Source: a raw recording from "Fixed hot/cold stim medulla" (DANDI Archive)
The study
The authors image live larval zebrafish by two-photon microscopy while the water flowing past them is warmed and cooled, to ask how medulla neurons represent hot and cold stimuli.

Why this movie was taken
It is one of many optical planes recorded one after another, each during its own run of the same sequence. Fish 88, 6 days old, nac -/-; Elavl3-H2B:GCaMP6s; plane index 4, aimed at the medulla (hindbrain), possibly including neighbouring regions. The indicator is in neuronal nuclei: each small spot is a nucleus, brighter when its neuron is active. One grey panel, 171 frames, 0-1068 s; each frame averages 15 raw frames (6.3 s), so faster events are blurred. Pixels 0.893 µm (field about 400 µm); light smoothing, fixed contrast, gamma 0.75. No motion or bleaching correction; focus may drift, speckle is photon noise, and orientation may be rotated or mirrored. Approximate water temperature (°C): 24.6 to 26 s; 18.6 at 77 s; 25.1 at 104 s; 23.9 at 136 s; 30.5 at 161 s; 28.4 at 194 s; 33.7 at 224 s; about 32.2 for 250-318 s; 18.2 at 415 s, held to 497 s; about 25 for 541-625 s; about 32 for 661-733 s; 25.4 at 807 s; 24.4 at 865 s; about 18 for 920-970 s; 28.3 at 1004 s; 25.1 at 1051 s; 29.8 at the end. The recording was not selected for its content and may be uneventful.

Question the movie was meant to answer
Does fluorescence of nuclei in this plane change with water temperature, and if so, which nuclei, where and when?

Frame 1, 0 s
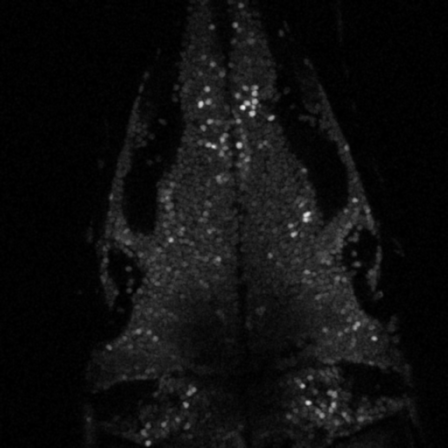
The hindbrain of this six-day-old larva is a paired sheet of densely packed neurons on either side of a midline. It narrows at one end, probably toward the spinal cord, and broadens toward the presumed rostral end, where separate nuclear clusters may belong to neighbouring brain regions. The large dark spaces flanking the narrow part have strips of labelled neurons along their outer edge, so they are probably fibre-rich neuropil, which a nuclear indicator leaves dark, rather than ear cavities. The smaller lateral cavities are less certain.

In fish, skin temperature is sensed by trigeminal and other somatosensory neurons, whose signals reach hindbrain circuits that also shape swimming. Some medulla neurons could therefore follow warmth, cold or the rate of change, while others follow the motor output. When a neuron fires, calcium enters and reaches its nucleus, where H2B-GCaMP6s brightens and then decays over seconds. The changing water temperature will test which cells follow it.

At about 24.6 °C, before the first large cooling, most neurons show only dim baseline signal. A sparse minority is bright: clusters beside the midline in the narrow medulla, more numerous on one side; a few lateral cells, brightest on that same side; and scattered cells in the rostral clusters. These may be spontaneously or tonically active, but one frame cannot separate activity from high indicator expression, and none can yet be called temperature-responsive.

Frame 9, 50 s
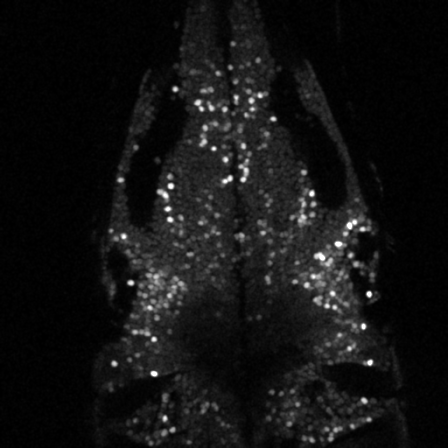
Cooling is accompanied by recruitment of a broad population of hindbrain neurons on both sides. Water began falling from about 24.6 °C after 26 s. Neurons in the broad lateral hindbrain, beside the smaller dark cavities, rise modestly by 31 s and strongly by 44-50 s, as calcium reaches their nuclei. The presumed rostral clusters and fainter rows flanking the midline also become more active.

These cells probably receive cold-sensitive somatosensory input, possibly trigeminal. They could instead encode falling temperature, arousal or swimming, and one cooling ramp cannot separate these. Cooling can itself alter GCaMP brightness, but the selective recruitment argues against that as the sole cause.

The caudal midline clusters and lateral columns beside the large cavities were already bright by 6-19 s and change less, so they look tonically active. The tissue outline shifted between 0 and 6 s, probably a focus change, so the initial one-sided bias should not be read as asymmetric activity.

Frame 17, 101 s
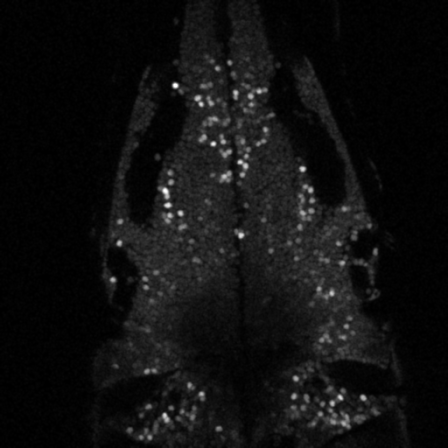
The cold-recruited population keeps building until the water reaches its minimum, then shuts down as the water rewarms. The lateral hindbrain neurons are already strong at 57 s. The rows flanking the midline fill in more gradually, and neurons in the narrow caudal medulla join mainly by 69-75 s, so recruitment spreads, perhaps from sensory-recipient cells to higher-threshold or motor-related ones. Activity is still high at 82 s, just past the 18.6 °C trough, but far weaker by 94 s and mostly gone by 101 s.

By 94 s the water was probably near 22-23 °C, similar to the temperature that accompanied strong activity during cooling. Slow indicator decay should have prolonged the signal, so falling temperature, or a response that adapts, fits better than absolute cold alone.

The caudal midline clusters and lateral columns stay bright, supporting tonic activity. Some rostral nuclei also remain active or brighten, possibly with warming, though a slight focus shift leaves this uncertain.

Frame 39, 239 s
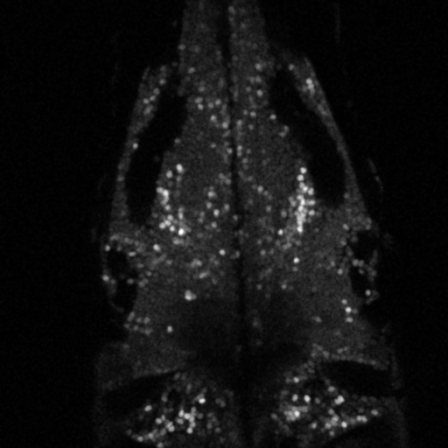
A second population is recruited only near the hottest water. Rewarming and the rise to 30.5 °C leave most hindbrain neurons quiet at 170 s, and they are still modest at 214 s. Recruitment starts at 220 s and is broadest at 226 s, right at the 33.7 °C peak, and many neurons remain active on both sides at 239 s. The columns beside the large dark cavities gain the most, their average signal rising by roughly two-thirds on one side and doubling on the other, joined by paramedian cells, the outer flanking strips and the presumed rostral clusters, which keep building to 239 s. The cold-recruited lateral field responds less. A high heat threshold fits better than warming rate, because faster warming at 136-161 s did not do this, though escape swimming or arousal could also drive it. A brief response to the first warm peak may have been missed.

At the caudal midline, a ring of nuclei is bright at 113-132 s and again at 188-195 s, with other cells bright at 101 and 170 s. The pattern of silent nuclei around them changes at the same times, so the focal plane has shifted between neighbouring cells, and the swap says little about whether any of them fire tonically.

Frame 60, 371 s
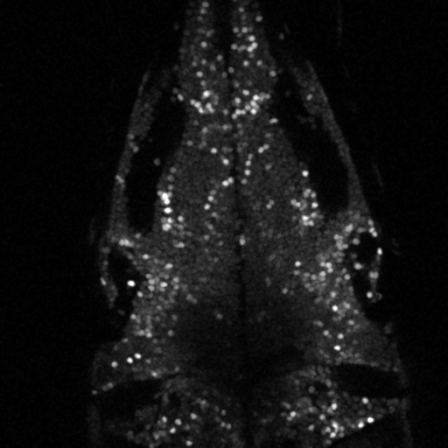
The heat-recruited neurons hold their activity through the warm plateau, then partly give way to a cooling-recruited population. The columns beside the large cavities stay bright through 327 s, with water near 32 °C, which suits coding of sustained warmth better than warming rate. On top of this, columns, outer strips and caudal medulla surge together at 283 s for about one frame, with blurred nuclei, although the water is steady. A swim or struggle is the likely cause, so part of the columns' activity may be motor or arousal-related. The columns thin by 352-371 s as the water falls, and the outer strips dim too, though slight focus drift may contribute. A subset of column cells stays bright, as before the first cooling, so the columns probably mix heat-driven and ongoing activity.

Paired clusters across the narrow caudal medulla brighten first, by about 339 s, when the water is still near 29 °C, followed by cells beside the midline. The lateral fields begin to join at 352-371 s, when the water was probably falling from about 27 to 25 °C, close to temperatures at which many of these regions began quiet. This strengthens falling temperature, or cooling relative to recent warmth, over absolute cold, although swimming or arousal remains possible and focus drift may add some caudal cells. Most paramedian cells have yet to follow, so the lateral fields still lead them.

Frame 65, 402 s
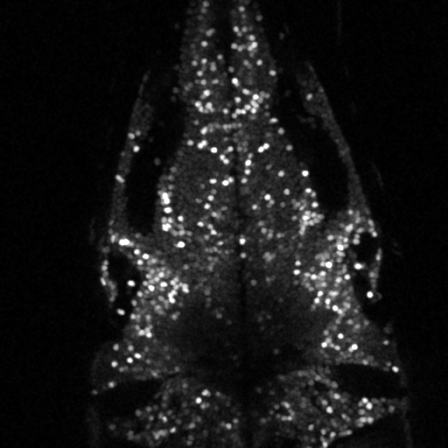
The cooling response deepens by adding neurons as the water falls, probably from about 25 to 20 °C. The lateral fields strengthen on both sides by 383-390 s. Paramedian cells that were faint or silent at 371 s then fill in through 390-402 s, along with more cells across the caudal medulla. Many neighbouring nuclei stay dim, so selective recruitment fits better than cold simply altering GCaMP.

The lateral fields again lead much of the paramedian recruitment, as in the first cooling, although some caudal and paramedian cells were already active. Neurons with different cold thresholds could produce this order, as could a circuit that integrates cooling over time. Cooling was probably fairly steady, so the continued growth is not what a pure rate code predicts, though slow nuclear calcium signals could also accumulate. The coming hold near 18 °C should help separate these.

The columns beside the large cavities also gain active cells, especially on one side, so they contain cooling-recruited neurons as well as the heat-driven and ongoing activity I described.

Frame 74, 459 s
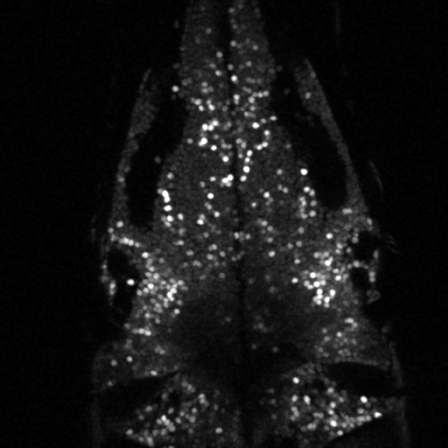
The cooling response peaks as the water reaches its minimum, then adapts in most regions while the cold is held. Paramedian and caudal neurons are strongest at 415-421 s and already ease by 427 s, when the lateral fields crest, about 10 s into the hold. All are sparser by 440 s except the inner part of one lateral field, although the water stays near 18 °C. A simple absolute-cold signal should have persisted, so this strengthens falling temperature or an adapting cold response. The fade outlasts the indicator's usual decay of seconds, so inputs or circuits probably adapt, or swimming and arousal subside.

Adaptation is uneven. The most caudal medulla and the part of the lateral fields beside the small cavities lose most activity, while compact groups on the inner side of both fields, and some paramedian cells, stay bright at 459 s. One inner group hardly declines at all, while its partner eases. These may report sustained cold. Altered tissue outlines at 452 s show a focus shift, so later cell-by-cell losses are uncertain, but the decline had begun before it.

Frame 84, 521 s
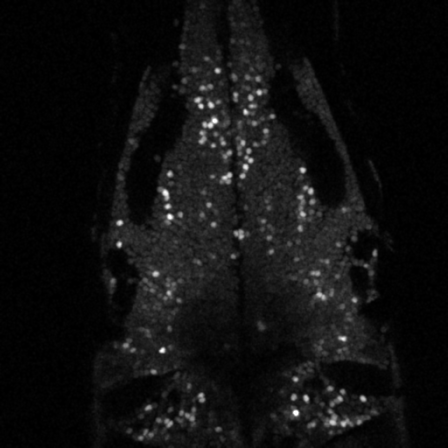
A subset of cold-recruited neurons signals sustained cold, then shuts off quickly on rewarming. The compact groups on the inner side of both lateral fields stay strong through the 18 °C hold and are still bright at 503 s, about 90 s after the temperature minimum. They weaken by 509 s and are mostly dim by 521 s, soon after warming began at about 497 s. Paramedian cells fade more gradually during the hold, then thin further.

This revises my emphasis on falling temperature: these groups carry a cold signal while temperature is steady. Yet they are quiet at probably near 22 °C, a temperature at which they were active during cooling, so warming probably suppresses them too. In mammals, cold fibres likewise fire in steady cold and are silenced by warming.

The columns beside the large cavities and many caudal paired cells dim less, consistent with ongoing activity. A small midline cluster brightens by 490 s, before rewarming, and persists; its cause is unclear.

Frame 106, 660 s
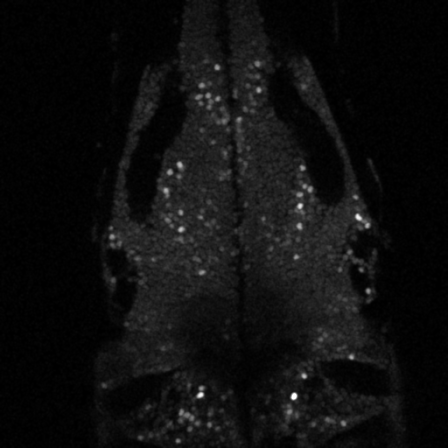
Neutral water leaves the cold-recruited population quiet, and renewed warming has not yet brought back the broad heat response. The inner lateral groups are dark by 547 s and remain so through 635 s, near 25 °C, so their earlier activity was not merely a slow indicator tail. Many caudal and paramedian neurons also fall silent.

The quiet is broken at 534 s, while the water is still warming, when the outer strips and some column and paramedian cells brighten on both sides and fade again by 540 s. So brief and bilateral an event looks more like a swim or struggle than temperature coding, although no tail recording confirms it.

A bright caudal ring beside the midline at 547-597 s, the same cells seen at 113-132 and 188-195 s, is replaced by other cells at 616 s as the pattern of surrounding silent nuclei changes. This is a focus change. The caudal group dims further by 660 s as the water nears 32 °C, and warmth may suppress it, but the plane has moved again by then and could explain the loss by itself.

At 660 s, a few cells beside the small lateral cavities brighten on both sides, perhaps early warmth-responsive neurons, although the focus change could have brought them into view. The columns remain sparsely active, compatible with a high or delayed heat threshold.

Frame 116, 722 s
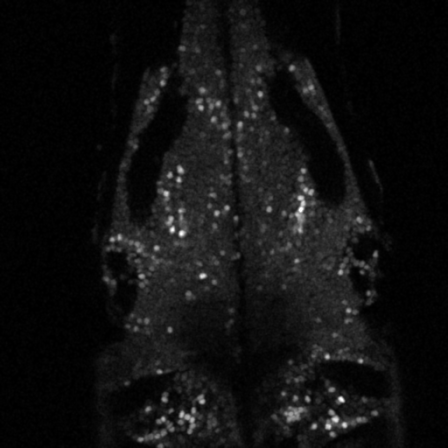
Sustained warmth near 32 °C again recruits heat-associated neurons on both sides, but gradually and less broadly than at the first heat peak. The columns beside the large cavities strengthen by 672 s, ease by 691 s, then brighten again by 722 s, mainly on one side. Because the water is roughly steady, that fluctuation probably reflects ongoing or motor-related input layered on heat drive.

The outer strips gain bright cells from 691 s that persist through 722 s, and the presumed rostral clusters fill in progressively. Slight focus shifts could add or remove single cells, but the return of the same regions favours a real warm response. A slow build on a plateau argues against warming rate, and suggests a circuit that integrates heat. It also corrects my earlier reading: these cells do not need the 33.7 °C peak.

The brightest early cells beside one small cavity fade by 691 s, so they may signal warming or adapt. The cold-recruited inner lateral groups stay mostly silent.

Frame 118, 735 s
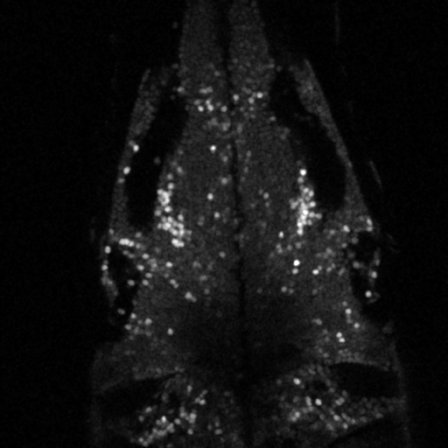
The columns beside the large cavities surge on both sides while the water is still near 32 °C, so a temperature change is unlikely to be the trigger. Many more column cells brighten together by 729 s, along with the outer strips, neurons across the narrow caudal medulla and cells near the small cavities. Such abrupt, widespread recruitment fits a swim, struggle or arousal event, perhaps made more likely by sustained heat, and it resembles the one-frame surge at 283 s on the previous warm plateau. Some nuclei look smeared at 729 s, consistent with movement, but no tail recording confirms it.

By 735 s the columns remain strong and densely active, whereas the outer strips and caudal medulla are back to their earlier level. The cavity outlines and the pattern of silent nuclei have changed, so the tissue settled at a slightly different depth after the event, and that probably explains part of the loss.

This weakens a reading of the columns as purely heat-integrating: their warm-period activity may partly reflect motor or arousal state.

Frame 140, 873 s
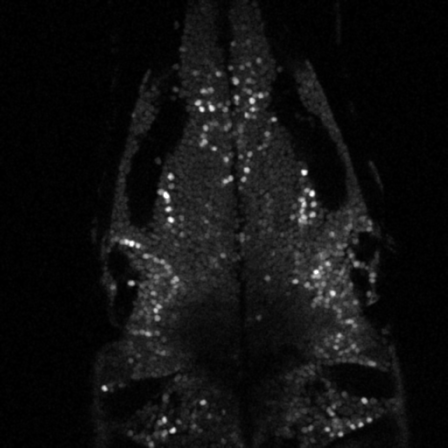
Cooling from 32 °C shuts down the heat- or arousal-related neurons and briefly engages the cold population, even though the water only reaches about 25 °C. The columns beside the large cavities lose most active cells by 779 s, leaving a short chain on each side that stays bright through 873 s, probably their ongoing members. The outer strips also quieten by 804 s.

The lateral fields brighten on both sides by 804 s, as the ramp ends, crest at about 811-823 s at roughly half the strength reached at 18 °C or less, and ease by 842-848 s near 25 °C. They were quiet at this temperature after warming from the cold, so they probably signal cooling relative to recent warmth, and adapt. At 873 s, as the next cooling begins, they brighten again, including a curved band beside one small cavity; the rest of the cold population has yet to follow.

Caudal and paramedian cells near the midline strengthen by 804 s and then persist in nearly the same positions. They may be ongoing cells released from warmth, or cells recruited by cooling, but the focal plane also drifted during the ramp, so this evidence is weak.

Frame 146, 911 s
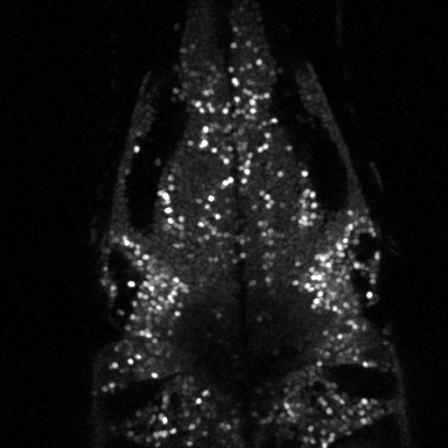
The cold-recruited neurons return in the same order as in the first cooling, now from neutral water. The lateral fields beside the small cavities build on both sides from 880 s and are densely active by 892-898 s, at probably about 21 °C. The paramedian rows are still near baseline at 886-892 s, emerge at 898-905 s and brighten steadily through 911 s, near 19 °C, while the caudal medulla and rostral clusters add cells.

This repetition makes incidental swimming or arousal a weaker explanation. The paramedian cells began to rise at about 20-22 °C in all three coolings, although that took roughly 25 s in the first, nearly 80 s in the slower second and about 40 s here. A cold threshold therefore fits better than integration of cooling time. The lateral neurons, which began to rise at about 22-25 °C and responded even near 25 °C after warmth, probably signal relative cooling first.

The column chains and many caudal cells keep their positions, so focus shift cannot explain the recruitment.

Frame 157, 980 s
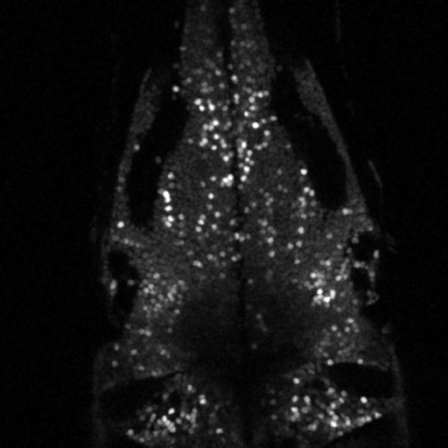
The cold population peaks as the water reaches about 18 °C, then adapts during the hold, as it did in the second cooling. By 924 s the paramedian rows, caudal medulla and one column have added many cells. The most caudal neurons fade first, by 936-942 s; extra column cells and the outer parts of the lateral fields thin by 955 s, and the paramedian rows dim more gradually. Column chains and midline cells hold their positions through 967 s, so this fading is real adaptation, which the focus shift at 452 s had left less certain.

Neurons on the inner side of the lateral fields again carry sustained cold, remaining active at 967 s. By 980 s, about 10 s into rewarming and probably at only 19-21 °C, they have lost about a third of their added signal, and one side is clearly fainter than the other, although they fired strongly at these temperatures during cooling. That supports suppression by warming. Many caudal midline cells and rostral clusters stay bright, so the loss is selective.

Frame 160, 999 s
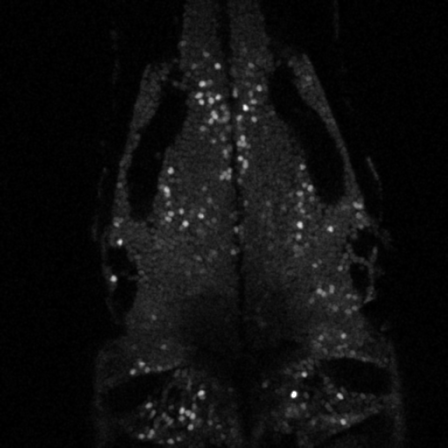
Rewarming silences the rest of the cold population, as after the 18 °C hold at 497 s. The paramedian rows dim by 986 s and are nearly gone by 993 s, when the water was probably near 24-25 °C. The inner lateral group on one side fades over the same period, while a few cells in its partner stay active to 999 s, so the shutdown is uneven, perhaps because the plane cuts the two sides at different depths. Slow nuclear calcium decay means firing probably stopped earlier than the fluorescence suggests, close to the start of warming.

The column chains, caudal midline cells and rostral clusters also dim but keep many members. Warmth may suppress ongoing activity, but the tissue also moves by about 4 µm along the body axis and the focal plane changes between 980 and 999 s, so individual losses there cannot be assigned to warmth. The loss across whole cold-responsive fields is too broad for that.

Against this decline, a few cells near the column ends and small cavities brighten by 993-999 s, on both sides. They resemble the early warmth-associated cells at 660 s, but the surrounding silent nuclei show that the focal plane has returned to nearly the same depth as at 660 s, so their reappearance is only weak evidence of a warm response. The broad heat response is still absent.

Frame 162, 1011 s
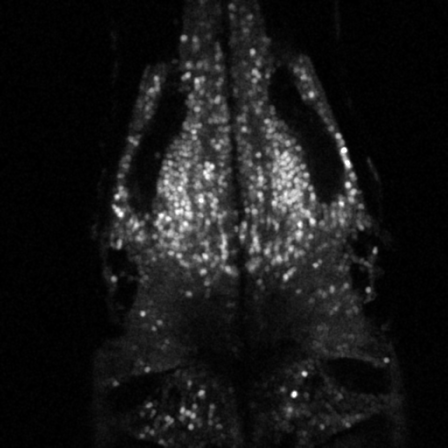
Neurons of the caudal two-thirds of the medulla fire almost together, in the broadest recruitment so far. At 999 s they are nearly all silent. By 1005 s, as the water reaches a plateau near 28-29 °C, the columns beside the large cavities and the outer strips rise on both sides. By 1011 s they are densely bright, with average column signal about three and a half times that at 999 s, and paramedian rows and the narrow caudal medulla have joined. The more rostral hindbrain and rostral clusters change little, so this is not a general change in indicator brightness.

Similar water near 28-30 °C left these cells mostly quiet at 170-214 s, so absolute heat cannot explain the surge. The fast 10 °C warming from cold may have triggered it, probably through a struggle, swim or arousal state like that suspected at 283 and 729 s; smeared and elongated nuclei hint at movement. The water had not yet begun to cool, so cooling is not the trigger. This weakens a pure heat-threshold or heat-integration reading of the columns, since they also take part in brief mass firing.

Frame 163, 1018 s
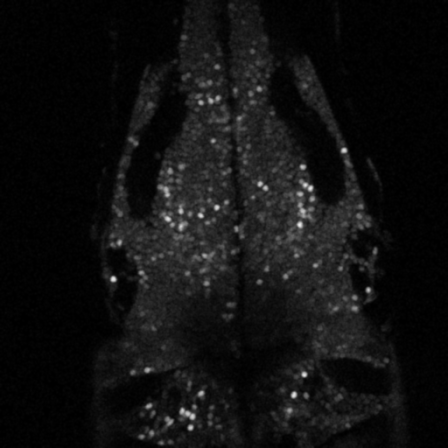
The mass firing of the caudal medulla ends within one frame, leaving a sparse set of active neurons: the column chains, a row of cells across the narrow caudal medulla, scattered paramedian cells and a few beside the small cavities. The water is still held near 29 °C, so no temperature change accounts for the ending.

The nuclei that surged retain about a sixth of their extra fluorescence at 1018 s and less than a tenth by 1024 s. The faint residue roughly follows the pattern of the surge, as expected if the same nuclei are recovering. The quiet nuclei in this part of the medulla match the same depth before, during and after, so a tilt to another plane is unlikely; the elongated paramedian nuclei seen at 1011 s are better explained by movement during the averaging.

The neurons therefore probably fired together for several seconds and stopped. Other recordings in this dataset, from another plane of this fish and from another larva, show similar brief mass firing at the same fast warming, with comparably quick recovery. A struggle or escape bout is the likely cause, but no tail recording confirms it, and it may say more about motor or arousal state than about temperature.

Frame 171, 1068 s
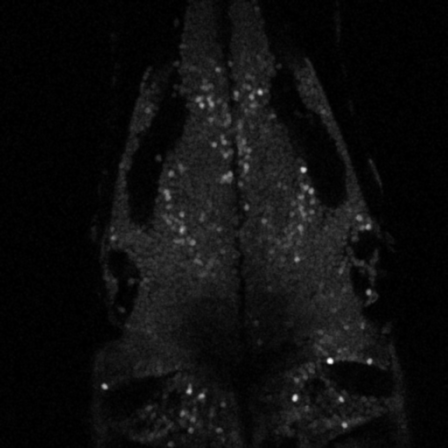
Mild cooling fully engages neither the cold nor the heat population. As water fell from about 28.9 °C at 1019 s to 25.1 °C at 1051 s, the lateral fields rose only slightly, although they responded clearly near 25 °C after cooling from 32 °C. They probably need a larger or longer temperature drop, or are still suppressed by recent warming. By 1062-1068 s, as water rewarms toward 29.8 °C, they are back at baseline.

The most obvious change is at the caudal midline, where a ring of nuclei on one side roughly doubles in brightness from 1024 to 1037 s and fades again by 1056 s. These are the same cells that were bright at 113-132, 188-195 and 547-597 s, and the silent nuclei around them show that the focal plane passed through the same depth each time. Most of the rise and fall is therefore probably focus on persistently active cells, not a response to cooling. Within that plane the ring was brighter near 25 °C than near 27-29 °C, so warmth may still weaken these cells to some degree.

Column chains persist, while the rostral clusters dim slightly, leaving a few bright cells near their edges.

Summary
The larva's medulla responds to cooling through at least two groups of neurons, probably driven by trigeminal or other somatosensory input. In all three large coolings (26-77, 318-415 and 865-920 s), the lateral fields brightened first and many paramedian neurons joined in colder water. Most then adapted while the cold was held, but inner lateral groups stayed active until rewarming (503-521 and 974-999 s). The lateral fields also responded to cooling from 32 to only 25 °C (804-823 s), so they probably signal cooling relative to recent warmth.

The presumed rostral clusters, columns beside the large cavities and outer strips were more active in sustained warmth (226-327 and 697-722 s). The response was weaker and less consistent than the cold response. Brief mass surges of columns, outer strips and caudal medulla rode on top of warmth or warming at 283, 729 and 1005-1011 s, with a smaller one, mainly in the strips, at 534 s. They were probably real firing linked to struggles or arousal, not steady thermal coding. Column chains and caudal midline cells were often active at other times, suggesting ongoing activity.

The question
The movie answers it partly. For cold the answer is fairly clear: fluorescence rises on both sides in the lateral fields and paramedian rows during each large cooling, as at 44-82, 371-427 and 886-924 s. Sustained cold activity in the inner lateral groups is clear at 459-503 s and persists to 974 s. They are dark at 547-635 s. The rapid shutdown on rewarming also appears in another plane of the same fish.

For heat the evidence is weaker. Columns, outer strips and above all rostral clusters are brighter at 239-327 and 722 s, even against neutral frames of matching focus, but columns and strips remain modest at 170-214 s, and the broad response is absent at 1068 s. The focal plane moves with each temperature change, so cells can seem to switch with temperature when only the depth has changed. This, 6.3 s averaging and unrecorded swimming prevent reliable assignment of tuning to single nuclei.

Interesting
1. The inner lateral groups fire at about 21-22 °C during cooling but are mostly silent near that temperature during rewarming at 521 s. Inhibition by warming or inherited receptor adaptation could explain this. I am fairly confident of the asymmetry, not its cause. Slow triangular ramps with motion correction, then blocking inhibition or silencing trigeminal inputs, would test it.

2. The lateral fields lead the paramedian rows in all three coolings, by roughly 10-30 s, and the paramedian rows begin at about 20-22 °C whatever the cooling speed. The lateral cells could relay relative cooling to neurons with a colder threshold. I am fairly confident of the order; a connection is a guess. Faster imaging, several cooling rates and lateral ablation would separate relay from threshold.

3. The caudal medulla fires almost as one at 1005-1011 s, during the fastest warming, and stops within a frame or two. Another plane of this fish and another larva show similar surges at that same warming, so rapid warming from cold may trigger an escape or struggle. I am fairly confident the firing is real and not a tilt; the trigger is a guess, because similar surges also occurred at steady warmth. Tail recording, and warming at several speeds to the same end temperature, would test it.

